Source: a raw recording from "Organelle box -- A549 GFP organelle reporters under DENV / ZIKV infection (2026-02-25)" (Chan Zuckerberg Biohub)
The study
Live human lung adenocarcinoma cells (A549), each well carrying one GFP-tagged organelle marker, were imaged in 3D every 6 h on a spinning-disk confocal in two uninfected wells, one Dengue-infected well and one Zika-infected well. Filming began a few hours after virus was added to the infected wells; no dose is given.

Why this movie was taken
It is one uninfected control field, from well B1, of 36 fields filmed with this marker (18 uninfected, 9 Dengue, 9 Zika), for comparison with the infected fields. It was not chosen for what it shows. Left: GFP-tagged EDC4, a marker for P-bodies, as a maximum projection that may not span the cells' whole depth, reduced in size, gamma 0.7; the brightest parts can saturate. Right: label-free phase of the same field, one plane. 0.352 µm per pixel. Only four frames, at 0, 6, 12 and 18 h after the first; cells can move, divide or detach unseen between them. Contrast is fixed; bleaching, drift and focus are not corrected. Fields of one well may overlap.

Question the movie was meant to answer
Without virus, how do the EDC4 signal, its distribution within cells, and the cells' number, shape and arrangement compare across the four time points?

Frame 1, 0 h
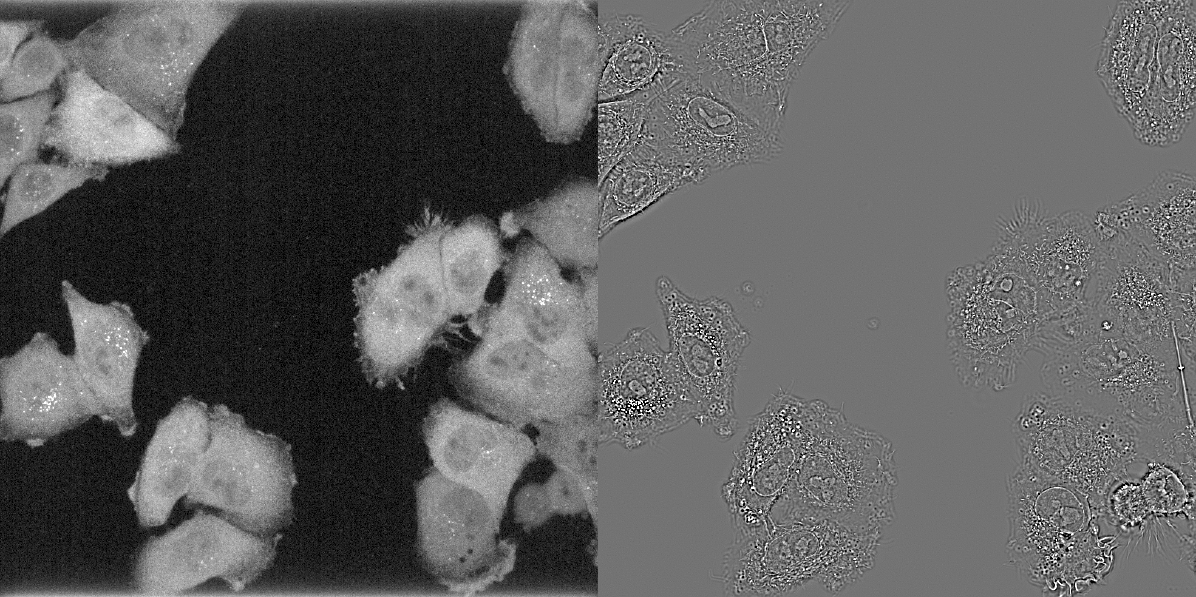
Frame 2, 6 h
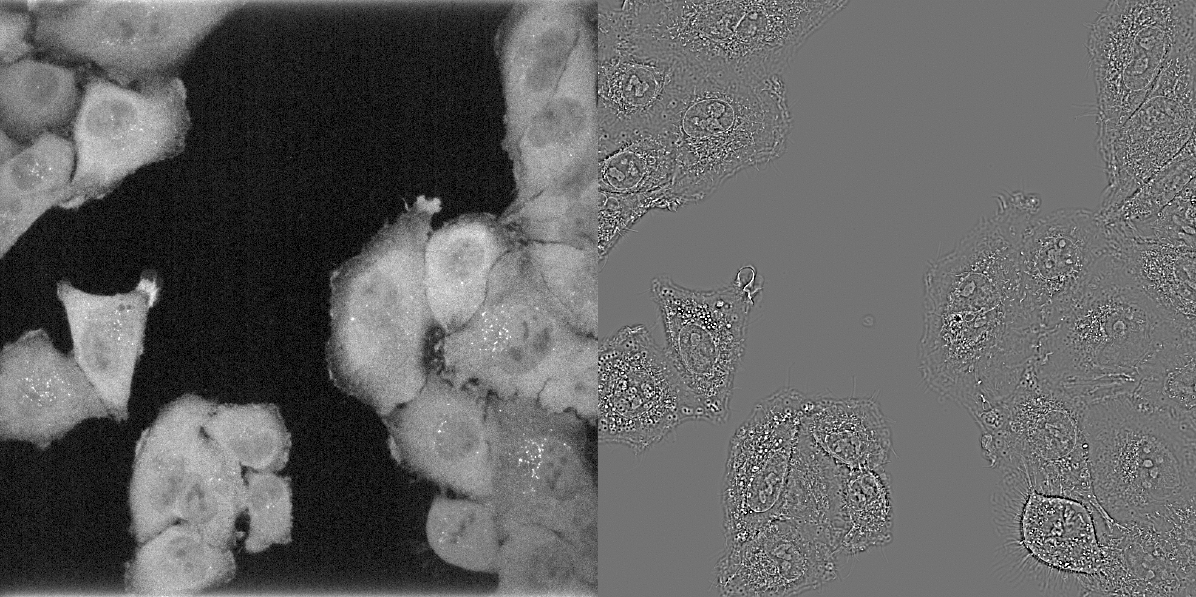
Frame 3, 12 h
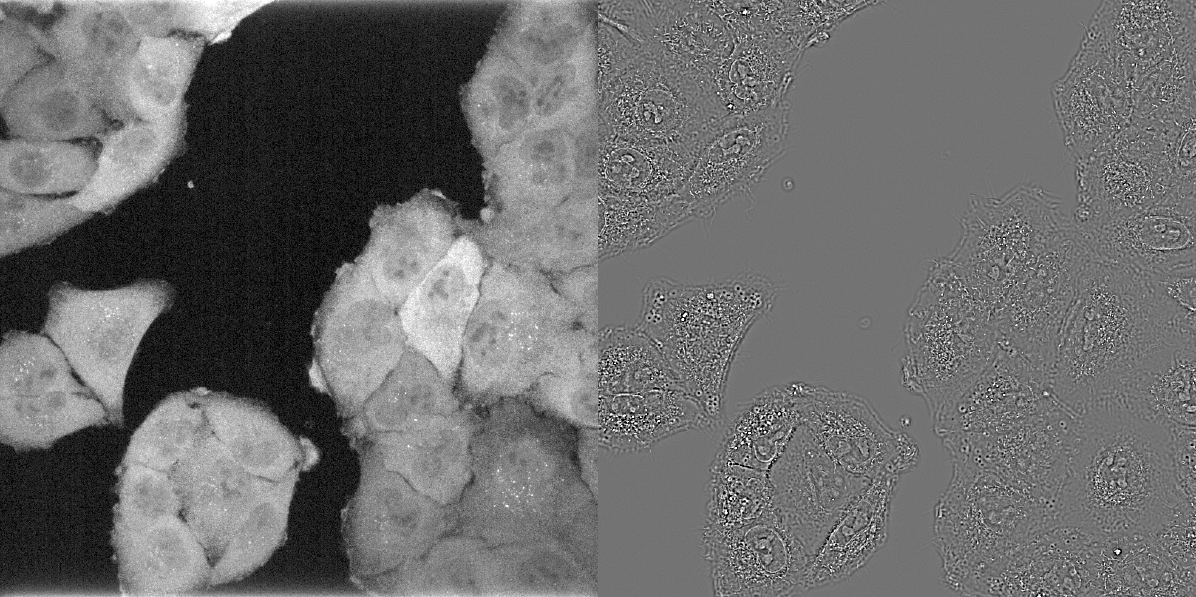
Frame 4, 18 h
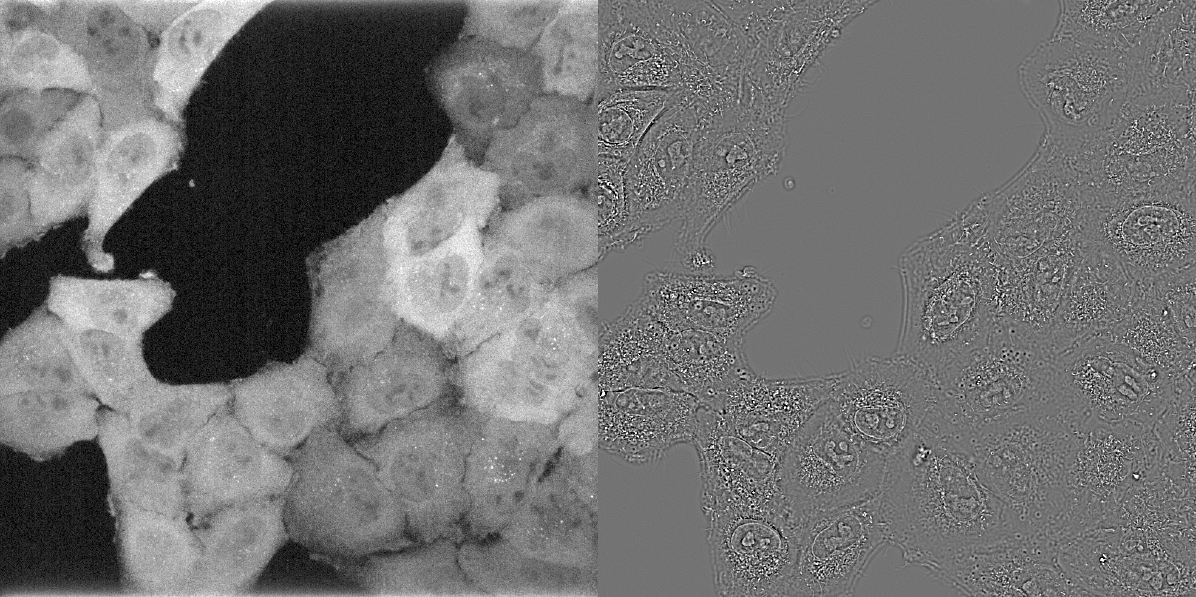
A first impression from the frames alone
Brightest EDC4 puncta decline over 18 h without virus while cytosolic EDC4 does not fall. The frames show the brightest juxtanuclear puncta becoming rarer (44, 40, 21, 15 in my earlier counts) while cell cover grows and the diffuse signal holds up. The notes record a similar fall in three other uninfected fields from two wells. Uniform GFP bleaching or defocus fits poorly, because the cytosol is not dimmer and the remaining puncta are still sharp. By inference, P-bodies may relax after a handling or seeding stress, or respond to changing translation and mRNA supply. Alternatively, part of the punctate signal may be light-sensitive lysosomal autofluorescence. In either case an infected well could show the same loss with no viral cause.

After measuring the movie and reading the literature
Bright EDC4 dots get sparser, virus or not
In six of six filmed fields, infected or not, small bright EDC4 dots (presumed P-bodies) became about 2.5- to 19-fold sparser per cell area over 18 hours; cell growth and dimming explain part of it, and the cause of the rest is untested.

The tests that could name a cause are missing: there is no second P-body marker, untagged cell, full-depth stack or field first exposed late. What follows is a confirmed drift with an open cause.

A549 cells with GFP-tagged EDC4 start this movie with clusters of sharp bright dots beside the nucleus, presumed P-bodies. By 18 h most are gone although the cytosol is no dimmer. Bright puncta number 26, 37, 14 and 14 over the four frames while cell cover grows from 45% to 72%; net density falls from 27.0 to 4.4 per 10,000 um2. The raw count rises at 6 h before it falls, and the 12 h value is noisy. Puncta pasted from the first frame into later frames are recovered about equally.

Density falls in six of six fields, including one Dengue and one Zika field, by about 2.5- to 19-fold. So a fall in an infected well is not by itself evidence of viral action. All come from one experiment with four wells.

Two ordinary processes explain part of it. Cells multiply, spreading puncta over more area, and P-bodies are reported to dissolve in mitosis. Five fields also dim by 8-17%. Dimming each field's first frame by its own amount predicts the final raw count in one of six (uninfected2_5, 21 seen, 18 expected). In the other five the final count is lower than predicted: 14 v 27 in the main movie and 6 v 45 in uninfected1_4, but only 27 v 38 in ZIKV_8.

Of four cells followed by hand, three lose puncta beyond dimming before any visible division: 10 to 1 by 12 h, 13 to 6 by 6 h and 13 to 1 by 18 h. The fourth falls from 6 to 1, as its own dimming predicts.

The maximum projection could contribute. It may not span the cell, and phase detail weakens in the main-movie cells, though not in the other tracked pair. Autofluorescent lysosomes are also possible: puncta overlap phase granules weakly in general but above chance in some fields.

I favour partial dispersal of EDC4 foci early in filming, at about one in three; relaxation after handling is inference. No paper accompanies the record. The nearest paper opened measures viral P-body loss against time-matched mock cells, the safeguard this drift calls for. What remains new is a control warning.

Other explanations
1. Growth, division and cell-cycle change, about 30% as main cause and surely a contributor. For: cover rises 1.5- to 1.9-fold in uninfected fields; mitoses are visible; P-bodies are reported to dissolve in mitosis; uninfected2_5 changes only 26 to 21 in raw count, so growth and dimming suffice there. Against: three tracked cells lose puncta before any visible division.
2. Bleaching, light response or thinning, about 20%. For: it explains the fourth tracked cell fully and the raw count in uninfected2_5; medians in the clean mask fall 8-17% in five fields by 18 h. Against: main does not dim (ratio 1.01), and four other fields lose more than dimming predicts. Border regions are not richer in puncta late on in most fields (main 18 h edge 20.1, interior 25.2), though uninfected1_4 is slightly richer at its edge (16.1 v 13.4); this test is weak since neighbouring fields may overlap. Selective bleaching of slowly renewed puncta is not excluded.
3. Bleaching lysosomal autofluorescence, about 10%. For: puncta lie in granule-rich zones, with small positive correlations to phase at zero offset, and some fields show phase contrast at puncta above nearby controls (DENV_1 z 3.4-5.8, ZIKV_8 z 3.7-8.3, uninfected1_2 12 h z 6.2). Against: main shows none (z -0.3 to 1.3), correlations are at most 0.065, and granules persist. One phase plane cannot exclude it.
4. Projection window, focus drift or flattening, about 5%. For: phase fine detail falls in both main-movie cells (44.6 to 36.5; 38.9 to 34.9), phase contrast falls in most controls, and mean punctum profiles are somewhat wider at 2-3 pixels late in the main movie (0.08 to 0.21 at 2 pixels). Against: phase detail is unchanged or higher in the uninfected1_4 pair (31.4 to 32.4; 47.7 to 52.9).

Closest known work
Nearest: PMC9439236 (passages opened), coronavirus loss of P-bodies measured as DDX6 and Hedls/EDC4 puncta against time-matched mock cells. Same: P-body puncta in infected and uninfected cells. Differs: fixed cells, viral loss; the passages read do not describe a falling mock baseline.
PMC12873205 (passages opened): review; P-bodies dissolve in mitosis, form in G1, enlarge in interphase and respond to stress. Same kind of virus-free change; no drift during filming.
PMC4356155 (passages opened): GW bodies vary with cell cycle; different marker.
PMC3939463 (passages opened): review saying P-bodies are disrupted in flavivirus infection; the works it cites were not opened.
PMC9987799 and PMC3179929 (passages opened): EDC4 scaffold interactions and GW/P bodies in astrocytes; no matching time course in the passages.
Left as new: only the measured drifting baseline in this A549 EDC4 time course.

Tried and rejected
Coarser filters: dark-peak controls rise with area, nucleoli and edges; net counts became negative. The tracked-cell counts in a check used such a filter and are replaced by a check. Relative thresholds do not fall: puncta relative to local cytosol rise in raw number in several fields, e.g. uninfected2_5 75 to 199 above 0.2; these mix noise with puncta in dim cells, but this went against the reading. An apparent ZIKV exception in a check (54.5 to 47.8) became 25.2 to 10.3 with the clean filter; no virus effect is claimed, and late ZIKV cells look altered. My first draft said undivided cells in uninfected1_4 could not be explained by dimming; a check shows this holds for one of the two only. Searches on density, medium change and temperature found nothing relevant.

